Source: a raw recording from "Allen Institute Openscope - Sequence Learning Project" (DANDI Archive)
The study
Head-fixed mice on a running wheel passively watch three 2 s greyscale natural movie clips (A, B, C) while two-photon microscopy images four visual cortical areas at two depths each. Random-order sessions come before and after training on the fixed sequence A-B-C, to ask whether cortical neurons come to predict a learned sequence.

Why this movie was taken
One of many recordings, not chosen for its content; a random-order session with no earlier training on record. Awake male mouse 695164 (136 days; Cux2-CreERT2;Camk2a-tTA;Ai93), posteromedial visual cortex (PM), 249 µm deep, 24 min into the session. GCaMP6f in upper-layer excitatory neurons brightens when a cell fires. Left: fluorescence. Right: same field as dF/F over each pixel's clip median, 0% black to +40% white; flickering speckle is noise. 142 frames, about 0.42 s apart, 0-59.32 s; each averages 4 raw frames, motion-corrected and smoothed, so fast events are blurred. Pixel 1.21 µm. Stimulus onsets (s): A 16.8, 22.8, 26.8, 34.8; B -1.3, 2.7, 8.7, 10.7, 24.8, 28.8, 38.8, 44.8, 50.8; C 0.7, 14.7, 20.8, 36.8, 48.8, 52.8, 56.8, 58.8; grey at 4.7, 6.7, 12.7, 18.8, 30.8, 32.8, 40.8, 42.8, 46.8, 54.8. Recorded running speed is 0 throughout.

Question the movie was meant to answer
Which cells, if any, change brightness, when, and is there any relation to the clips or grey screen?

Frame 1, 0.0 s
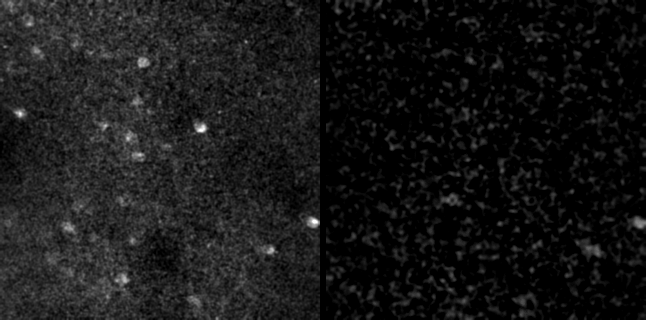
These are excitatory pyramidal neurons of upper-layer posteromedial visual cortex (PM), a higher area that receives input from primary visual cortex and other visual areas. When such a neuron spikes, calcium enters through voltage-gated channels and binds GCaMP6f, so its soma brightens within a fraction of a second and dims over roughly a second as calcium is cleared. In other work, upper-layer cells fire sparsely, and many respond only to particular features of a movie. Here the clips come in random order with no earlier training on record, so the session gives a baseline for sensory responses before any sequence can be learned. The mouse is not running, which removes locomotion as a source of changing gain.

Clip B has been playing for 1.3 s, and the population is mostly quiet. About twenty somata stand out from dim neuropil, but most show no dF/F signal, including the bright cell right of centre, so its brightness is probably high resting calcium or strong expression. The cell at the right edge is clearly above its median, with weaker elevations in the neuron nearest it and in a faint ring-shaped soma left of centre, its nucleus apparently free of indicator. One frame cannot tie these to clip B.

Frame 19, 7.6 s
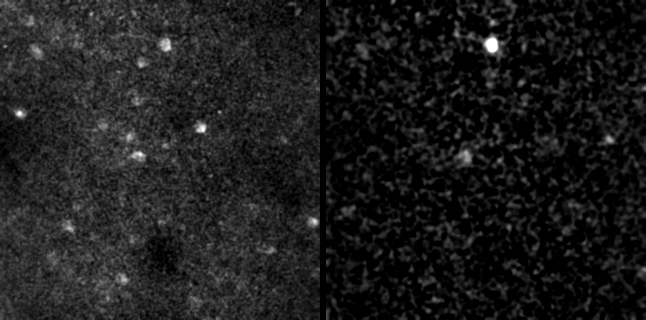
One pyramidal neuron near the top of the field fires strongly during grey screen. Its soma was still at baseline at 7.2 s but exceeds +40% dF/F by 7.6 s, so it probably fired a burst of spikes from a low resting calcium level. Grey has been on since 4.7 s, putting the onset 2.5 to 2.9 s after clip B ended. That is late for a simple offset response, so spontaneous recurrent activity or a change in arousal or gaze seems more likely. A soma left of centre and a small one toward the right edge rise weakly in the same frame, perhaps from shared input, though most neighbours stay quiet.

The right-edge neuron has been the most active cell so far. It fires separate bursts at 0.4, 3.4, 4.2 and 6.7 s, each followed by partial or full decay. The first comes late in a B clip, two fall 0.7 and 1.5 s into the next B, and the last falls at a grey-to-grey boundary, so no fixed clip phase drives it; slow internal excitability may group its bursts. The cell beside the dark vessel-like shadow brightened 0.6 s into clip C and was back at baseline by 2.1 s, a possible but unrepeated visual response.

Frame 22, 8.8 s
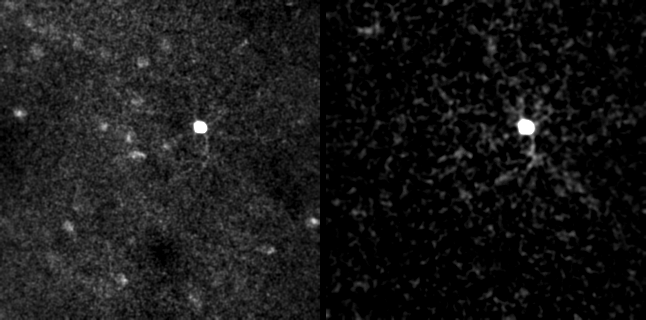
One pyramidal neuron, the bright cell right of centre, fires a strong burst. It was near its median at 8.4 s; by 8.8 s its soma is far above +40% dF/F and its dendrites are visible, including a process that branches tens of micrometres away. Spikes probably back-propagated into these branches and opened their calcium channels. They lie in the imaging plane, so they are probably basal or oblique dendrites. Its steady brightness thus did not mark an unresponsive cell.

Clip B began at 8.7 s, so a fast onset response is possible, but frame averaging cannot exclude firing just before it. The cell stayed near its median throughout the B that began at 2.7 s, so if B drives it, it does not do so every time.

The cell near the top decayed through 8.0 s to near baseline by 8.4 s, while grey was still on, as calcium cleared after a brief burst. Most neighbours stay quiet, so no population-wide response to B is visible yet.

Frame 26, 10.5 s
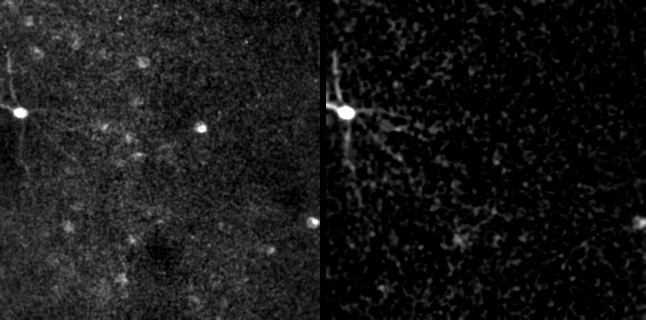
Another pyramidal neuron, the one near the left edge, fires a strong burst. It is near baseline at 10.1 s, but by 10.5 s its soma exceeds +40% dF/F. Several dendrites, some many tens of micrometres long, light up in the same frame. Back-propagating spikes probably drove calcium into these in-plane branches. Clip B has been on for about 1.8 s, so this could be tuning to a late feature of B or spontaneous firing. The next B starts at 10.7 s, too late to explain it unless the averaging window runs past that onset.

The right-edge neuron and a faint soma low near the centre rise weakly in the same frame, perhaps from shared input, though most cells remain quiet.

The earlier bursting cell fades through 9.7 s, is faint at 10.1 s and is back near its median now, so it did not keep firing strongly through B. Its dendrites were already lost in the noise by 9.3 s, partly because thin branches probably clear calcium faster.

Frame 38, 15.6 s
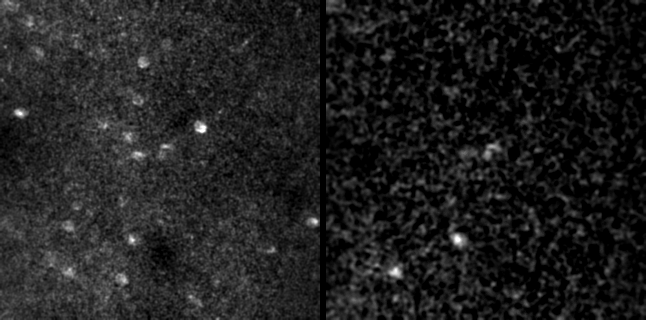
Two pyramidal neurons in the lower left of the field fire early in clip C. Both are near baseline through 15.1 s but rise well above their medians by 15.6 s, 0.9 s into the clip. The one nearer the centre, beside the dark vessel-like shadow, is the same cell that fired 0.6 s into the first C, so it has now answered both C clips at a similar phase; two trials cannot exclude coincidence. A weaker soma left of the bright right-of-centre cell joins them. The neuropil also rises diffusely, as it did less strongly 0.7 s into B (11.4 s), after being low in late grey. Visually driven axons and dendrites could produce this, though arousal could contribute.

The strongest somatic event since the last note came without a clip: at 13.5 s, 0.8 s into grey, the topmost soma of the upper-left cluster bursts to about +40% dF/F and is quiet by 13.9 s.

The left-edge neuron decays to baseline by 11.8 s but fires again, more weakly, at 12.6 s. That is 1.9 s into the second B, close to the 1.8 s of its first burst, so a late feature of B remains possible. The bright right-of-centre cell stays quiet in this B.

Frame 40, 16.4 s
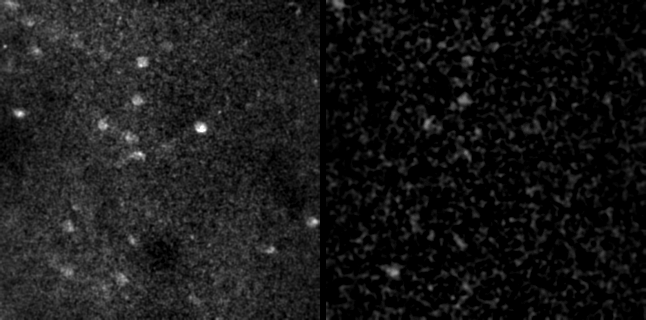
Activity passes to a different small set of pyramidal neurons late in clip C. Of the two lower-left cells, the one nearer the centre falls almost to baseline by 16.0 s, which fits a brief, few-spike event. The other stays bright at 16.0 s and fades only at 16.4 s, so it probably fired longer or a little later. The soma left of the bright right-of-centre cell also loses its signal by 16.0 s.

A neuron in the upper-left cluster rises at 16.0 s, 1.3 s into C, and is dimmer at 16.4 s, when another cluster cell rises weakly. Successive clip features could recruit different cells, but one pass cannot separate that from spontaneous firing. The faint 16.4 s rises could also reflect slight depth movement, since several cluster cells look sharper together.

The diffuse neuropil rise is gone by 16.0 s while C continues, so it was not sustained drive from the clip; an early visual response, brief arousal or movement remain possible.

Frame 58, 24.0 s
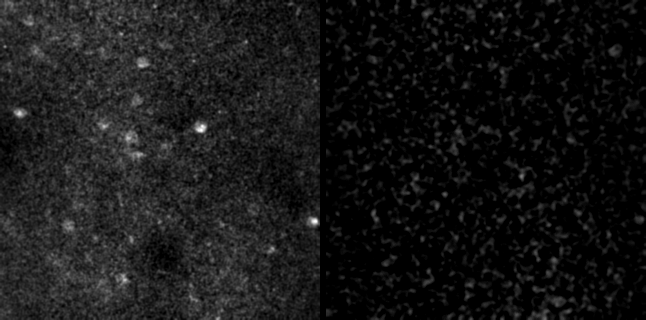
Strong firing is confined to a few pyramidal neurons, and clip A again finds dendrites at the top edge ready to fire. At 17.7 s, 0.9 s into A, the topmost soma of the upper-left cluster far exceeds +40% dF/F after a rise that began around 16.8 s. Long branched dendrites light up to its left. They run off the top edge without reaching that soma, so they probably belong to a neuron outside the field. At 23.6 s, 0.8 s into the next A, the same dendrites fire again, while the soma stays silent; the two are therefore separate cells. A second branched arbor at the bottom edge, right of the vessel-like shadow, fires with them. All are dark by 24.0 s, so these were brief bursts.

Late in the first A (18.5 s) a soma near the bottom edge bursts strongly, decaying into grey. Another cell fires late in grey (20.2 s), probably spontaneously. The right-edge neuron bursts at 20.6 s and again at 22.3 s, spanning grey and C.

At 21.5 s, 0.7 s into C, the cell beside the vessel-like shadow fires, as it did 0.6 to 0.9 s into both earlier C clips. Three of three makes a visual response to C more likely. The neuropil rises with it.

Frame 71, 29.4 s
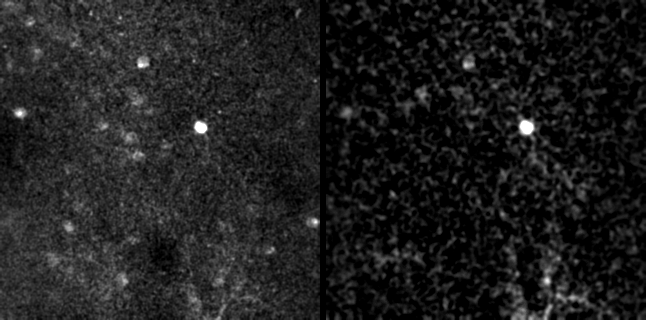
Dendrites at the bottom edge, right of the vessel-like shadow, fire early in two different clips. The branches active 0.8 s into clip A (23.6 s) light up again 0.9 to 1.3 s into B (25.7 and 26.1 s) and 0.6 s into the next B (29.4 s), while the A between them leaves them dark. They probably belong to a neuron outside the field or plane that clip onsets can recruit without strict selectivity.

Other cells fire singly. A lower-left soma bursts with a nearby process 0.4 s into B (25.2 s), perhaps visually driven. The bottom soma that fired late in the first A is active again at 24.4 s, 1.6 s into the second A, but not late in the third.

The topmost upper-left cluster cell is already active 0.1 s into A (26.9 s), together with a left-of-centre soma. It bursts strongly by 27.8 s, with dendrites leaving the soma, then decays as a soma just below it brightens. It has now peaked about 1 s into two of three A clips, though it also fired on grey and probably began this event around the clip change.

The bright right-of-centre cell starts rising at 29.0 s and bursts at 29.4 s, its second burst early in B, but it was quiet at 25.7 s. If B drives it, it does so unreliably.

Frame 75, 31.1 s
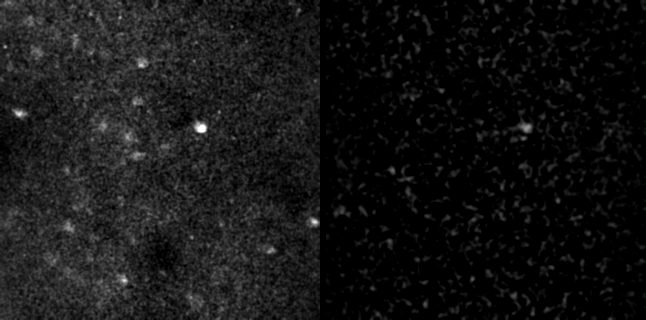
The bright right-of-centre pyramidal neuron keeps firing through most of clip B, unlike its earlier burst, which faded while B was still playing. Its soma shrinks slightly in dF/F at 29.9 s, then strengthens again at 30.3 and 30.7 s, so it probably fired at least one more burst rather than simply clearing calcium from the first. By 31.1 s, 0.3 s into grey, only a faint signal remains. This cell also faded within one frame at the end of its first burst, so the fall fits ordinary calcium clearance once spiking stops. Loss of visual drive could have ended the firing, though one offset cannot show it.

A lower-left neuron exceeds +40% dF/F at 30.3 s, 1.5 s into B, with a faint process beside it, and is near baseline by 30.7 s. That suggests a short burst with fast clearance, or brief passage through the plane. The bottom-edge dendrites are already near baseline at 29.9 s, so their early-clip event is brief. The neuropil is dim in grey, as before.

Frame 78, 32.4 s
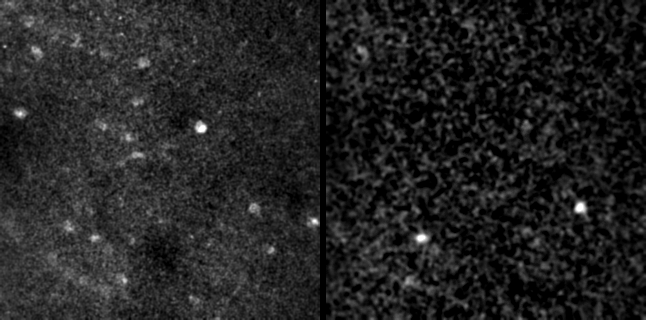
Without any clip on the screen, the network becomes briefly active again. At 32.4 s, 1.6 s into grey, two widely separated pyramidal neurons, one in the lower left and one left of the right-edge cell, exceed +40% dF/F together. The right-hand soma was lost in the neuropil at 32.0 s, so it probably fired a fast burst from low resting calcium. The lower-left cell had already shown a smaller event at 31.6 s that was gone by 32.0 s, suggesting a few spikes and then a stronger burst. An upper-left cluster cell and a second lower-left soma rise weakly.

The neuropil also rises across the whole field in this one frame, after staying dark through early grey. This weakens my earlier view that diffuse rises are visually driven: at least this one has no clip onset to explain it. A brief spontaneous network event, a change in arousal or a small axial shift could produce it. Shift alone would not easily explain two such strong, isolated somata.

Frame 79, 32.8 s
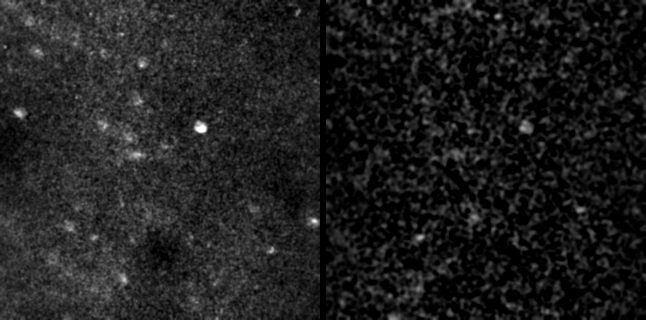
The brief spontaneous event is ending: both strongly active pyramidal neurons have stopped firing, or nearly so, and are clearing calcium. The lower-left cell and the one left of the right-edge cell drop from above +40% dF/F to weak residual signals within 0.4 s. This fits GCaMP6f decay after short bursts, with the lower-left cell keeping slightly more signal. A second grey period starts at about 32.8 s, but grey was already on the screen, so this boundary should bring little new visual input and is unlikely to have ended the firing.

The bright right-of-centre neuron, only faintly above its median at 32.4 s, now shows a weak rise across its soma. It may have fired a few spikes without clip B, though slight axial movement could also raise such a bright cell. A faint soma low near the centre is barely above noise.

The neuropil has lost about a third of its rise but is still well above its median, so my earlier description of a rise confined to one frame was too firm.

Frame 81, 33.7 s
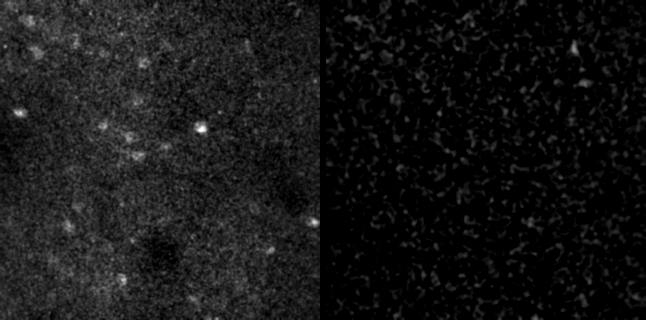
The spontaneous event passes to two other pyramidal neurons before the network falls quiet, all on grey screen. At 33.2 s, about 2.4 s after clip B ended, a neuron above and right of the bright right-of-centre cell reaches about +40% dF/F from an inconspicuous soma, and one in the upper-left cluster rises more weakly. The earlier pair is already near baseline. This handover resembles spontaneous recurrent activity recruiting different cells in turn, though chance firing could look the same.

By 33.7 s the cluster cell is lost in the noise and the upper-right soma keeps only a weak remnant, consistent with a few spikes followed by calcium clearance. A faint spot below it is barely above noise. The bright right-of-centre cell's weak rise is gone by 33.2 s, so it was not a sustained burst.

The neuropil is still raised at 33.2 s and drops below its median across the field by 33.7 s, so the diffuse rise lasted roughly a second without a clip. The tissue does not shift sideways as it ends, so fading network activity or falling arousal is the likelier cause; a change in depth cannot be excluded.

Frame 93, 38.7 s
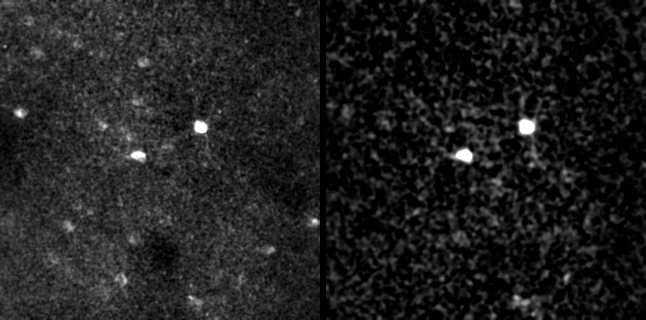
Clip A ends a quiet grey period by recruiting several pyramidal neurons. Only a weak remnant lingers late in grey, but 0.5 s into A (35.3 s) the topmost soma of the upper-left cluster and one left of centre rise, with weaker signals in the right-edge cell and in a soma below and left of the bright right-of-centre cell. The topmost soma stays raised through the clip and has now fired in three of four A clips. It fails in one and also fired on grey, so A probably drives it unreliably. The neuropil rises slightly and falls by 36.2 s.

Late in A (36.6 s) a compact, probably somatic structure at the bottom edge bursts, and it is still bright 0.2 s into C. It sits apart from the branched dendrites I described earlier, so it is another cell and was not switched on by C. At 37.0 s a different left-of-centre neuron fires with its dendrites. The cell beside the vessel-like shadow misses this C, its first failure in four.

The soma below and left of the bright right-of-centre cell rises from 38.3 s, and by 38.7 s both burst strongly. B starts at 38.8 s, so the first at least began late in C, although averaging may let B contribute to the second.

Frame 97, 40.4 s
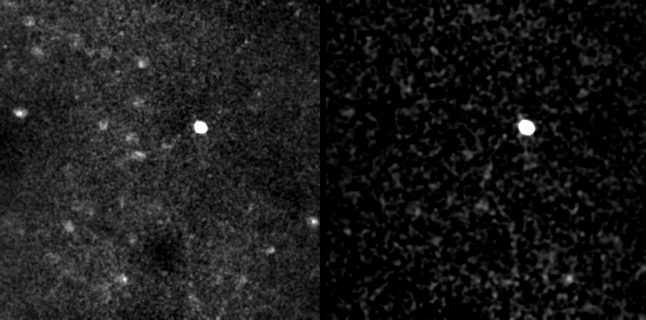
The bright right-of-centre pyramidal neuron keeps firing well into clip B. Its soma stays above +40% dF/F throughout, and its curved dendrite is strongest at 39.5 s, 0.7 s into B, clearer than at 38.7 s. Fresh spikes therefore probably reached these branches after B began. The dendrite remains visible at 40.0 s and is nearly lost by 40.4 s as the thin process clears calcium first; the rim of the soma dims too, so somatic calcium is also falling. Strong bursts have now accompanied three of the six B clips that began during the recording, so my doubt about B tuning should soften: B may drive this cell, but unreliably.

The soma below and left shrinks from 39.1 s and is nearly gone by 40.4 s, fitting one burst that decayed. A left-of-centre soma peaks at 39.1 s and fades by 40.0 s. The compact bottom-edge structure peaks again at 39.1 s, 0.3 s into B, but it was weakly active at 38.7 s and burst across the A-to-C change just before, so its firing does not single out B.

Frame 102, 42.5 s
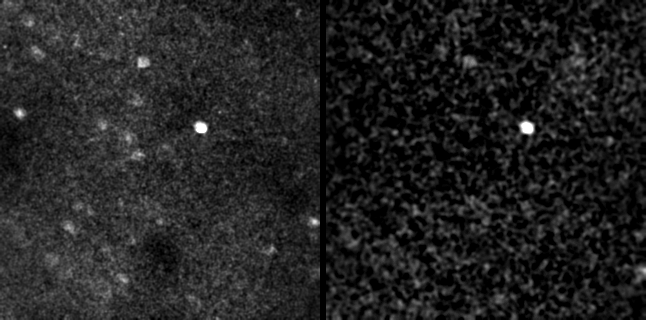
The bright right-of-centre pyramidal neuron keeps firing after clip B gives way to grey at 40.8 s. Its soma shrinks slightly in dF/F at 40.8 and 41.2 s, then enlarges at 41.7 and 42.1 s as a short process beside it reappears. That regrowth points to fresh spikes about 0.9 s into grey rather than slow clearance of the earlier calcium. By 42.5 s the soma is smaller again but still above +40% dF/F. This episode began around the end of C and outlasts B, so B cannot be its only drive: persistent internal or recurrent activity probably carries it on grey. That leaves open whether B strengthened the burst seen 0.7 s after its onset.

The topmost upper-left cluster soma is weakly raised at 41.2, 41.7 and 42.5 s, and a structure low at the right edge brightens at 42.5 s. The neuropil is dark early in grey but rises diffusely at 42.1 and 42.5 s, 1.3 to 1.7 s after B ended. The 32.4 s rise had similar timing and size, so a delayed rebound is possible, though spontaneous activity, arousal or movement remain alternatives.

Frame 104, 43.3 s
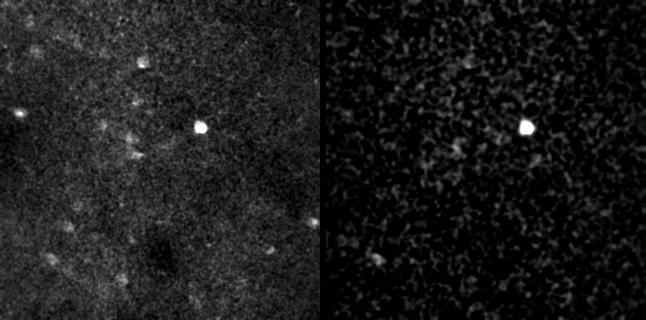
The bright right-of-centre pyramidal neuron fires a new burst on grey screen, about 2.5 s after clip B ended. Its soma falls from above +40% dF/F to a clearly weaker, unsaturated signal at 42.9 s, then is strongly above +40% again at 43.3 s, and its dendrite recovers with it. The dip probably marks a pause of a few hundred milliseconds in which calcium was cleared, and the rebound marks fresh spikes. Its long episode therefore looks more like repeated bursts than steady firing, still without visual drive from a clip. The tissue stays in register across the dip, so a sideways shift does not explain it, although a brief change in depth cannot be ruled out.

A lower-left neuron also brightens at 43.3 s, with a weaker rise in a left-of-centre soma, so sparse spontaneous firing extends beyond this one cell. The structure low at the right edge is dark by 42.9 s. The diffuse neuropil rise has about halved by 42.9 s and is small at 43.3 s, while grey continues, so it fades as the cell starts its next burst rather than following it.

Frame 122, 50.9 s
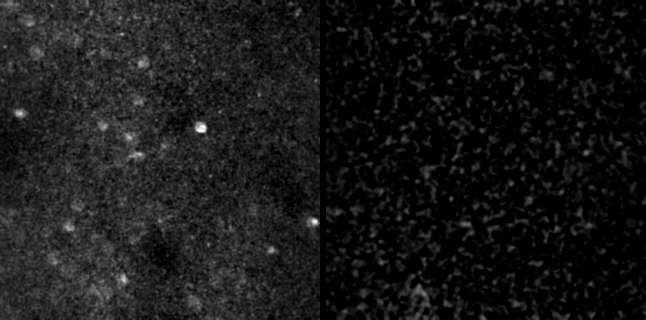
A neuron whose soma probably lies beyond the top edge fires a strong burst early in clip C. At 48.4 s, late in grey, its dendrites are dark, but at 49.6 s, 0.8 s into C, several branches exceed or approach +40% dF/F and taper into the field for over 100 µm. Back-propagating spikes probably loaded the whole arbor, since sister branches light up together. All are dark at 50.9 s. These are the same branches that fired 0.8 to 0.9 s into two A clips (17.7 and 23.6 s), so the neuron is not selective for one clip, though early clip drive fits all three events. One upper-left cluster soma bursts just before, at 49.2 s, and is already decaying, so it is unlikely to own them.

The bright right-of-centre cell ends its long episode on grey, leaving a weak residue by 44.6 s. It is only weakly raised 0.6 s into the next B and silent at 45.9 s, so this B does not make it burst. The cell beside the vessel-like shadow misses this C. The neuropil rises early in B and slightly early in C but is dark at 48.4 s, again favouring early clip drive without excluding arousal.

A faint bottom-edge patch at 50.9 s was already present at 50.5 s, before B began.

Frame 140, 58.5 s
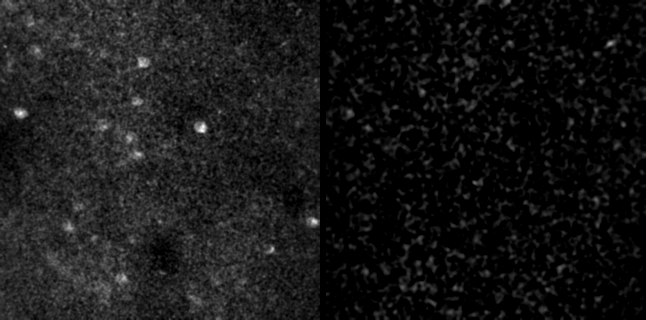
Sparse firing continues to move between pyramidal neurons as clips change. At 52.2 s, 1.4 s into B, a soma in the lower part of the upper-left cluster fires together with the faint one left of the bright right-of-centre cell that joined an early C response at 15.6 s; the bright cell is only weakly raised. By 53.4 s, 0.6 s into C, both are quiet and the bright cell bursts strongly with a short dendrite, then fires again at 54.3 s, so its bursts are not confined to B. It is quiet by 54.7 s, unlike the long episode around 40 s.

Grey is not silent: at 55.5 s, 0.7 s after C ended, the topmost upper-left cluster soma bursts, as it also did on grey at 13.5 s, so its repeated firing in A is not exclusive. A lower-left soma then brightens 0.4 s into C (57.2 s); it fired on grey at 43.3 s, so C is not required. The cell beside the vessel-like shadow rises with it and peaks at 57.6 s, 0.8 s into C. It has now fired early in four of seven full C clips, the most repeatable C-linked timing here, though it also rose weakly at the end of three B clips.

The neuropil rises at 52.2, 53.4 and 57.2 s and falls in grey, mostly favouring early clip drive without excluding arousal.

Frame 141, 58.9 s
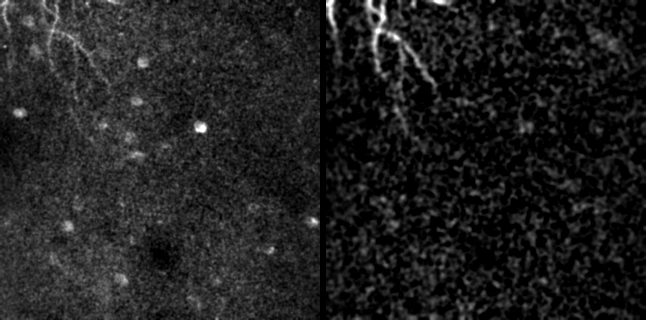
A neuron whose soma probably lies beyond the top edge fires another strong burst just as one clip C gives way to the next. Its branches were dark at 58.5 s, but by 58.9 s the thicker ones near the top edge exceed +40% dF/F, and the signal weakens along daughter branches reaching over 100 µm into the field. Back-propagating spikes probably loaded these branches together, with less calcium signal in the thin distal ones. They are the arbor active at 17.7, 23.6 and 49.6 s. A separate process in the upper-left corner and a body cut by the top edge light up too, as they did in all three earlier bursts. That repeated pairing favours one neuron, although tightly co-active neighbours could do the same.

The new C began only 0.1 s earlier, which leaves little time for visual drive, so firing may have begun late in the previous C or spontaneously; the averaging window leaves the order uncertain. The bright right-of-centre cell rises only weakly. The neuropil rises across the field, and the tissue stays in register, so sideways movement does not explain so strong a signal confined to these branches.

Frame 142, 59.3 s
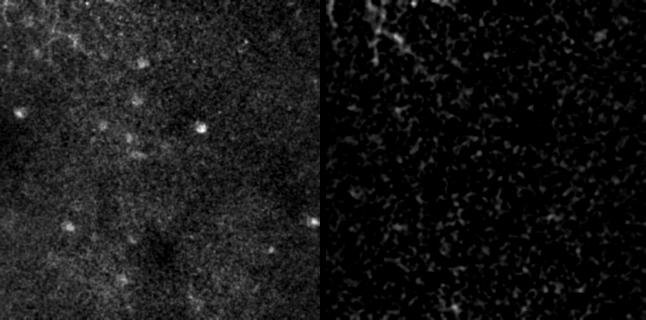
The neuron beyond the top edge has stopped firing strongly, and its dendrites are clearing calcium. Within 0.4 s the thin daughter branches sink into the noise, and the thicker branches near the top edge fall from above +40% dF/F to a weak, broken signal. Faster clearance in thin branches probably contributes, but they also started dimmer, so they would be lost first anyway. The process in the upper-left corner and the body cut by the top edge fade in parallel, as one neuron or a co-active pair would.

The new clip C, now 0.5 s old, recruits no clear somatic response. Only a faint bottom-edge spot rises, barely above noise, and the bright right-of-centre cell loses its weak signal. The neuropil, which rose around the clip change, falls below its median; that rise may already have been a very early response, or C drives it less when it repeats at once.

Over the minute, firing was sparse and shifting. The cell beside the vessel-like shadow fired early in four of seven full C clips, and the topmost upper-left cluster cell in three of four A clips. Both also failed or fired at other times, so any visual drive is unreliable.

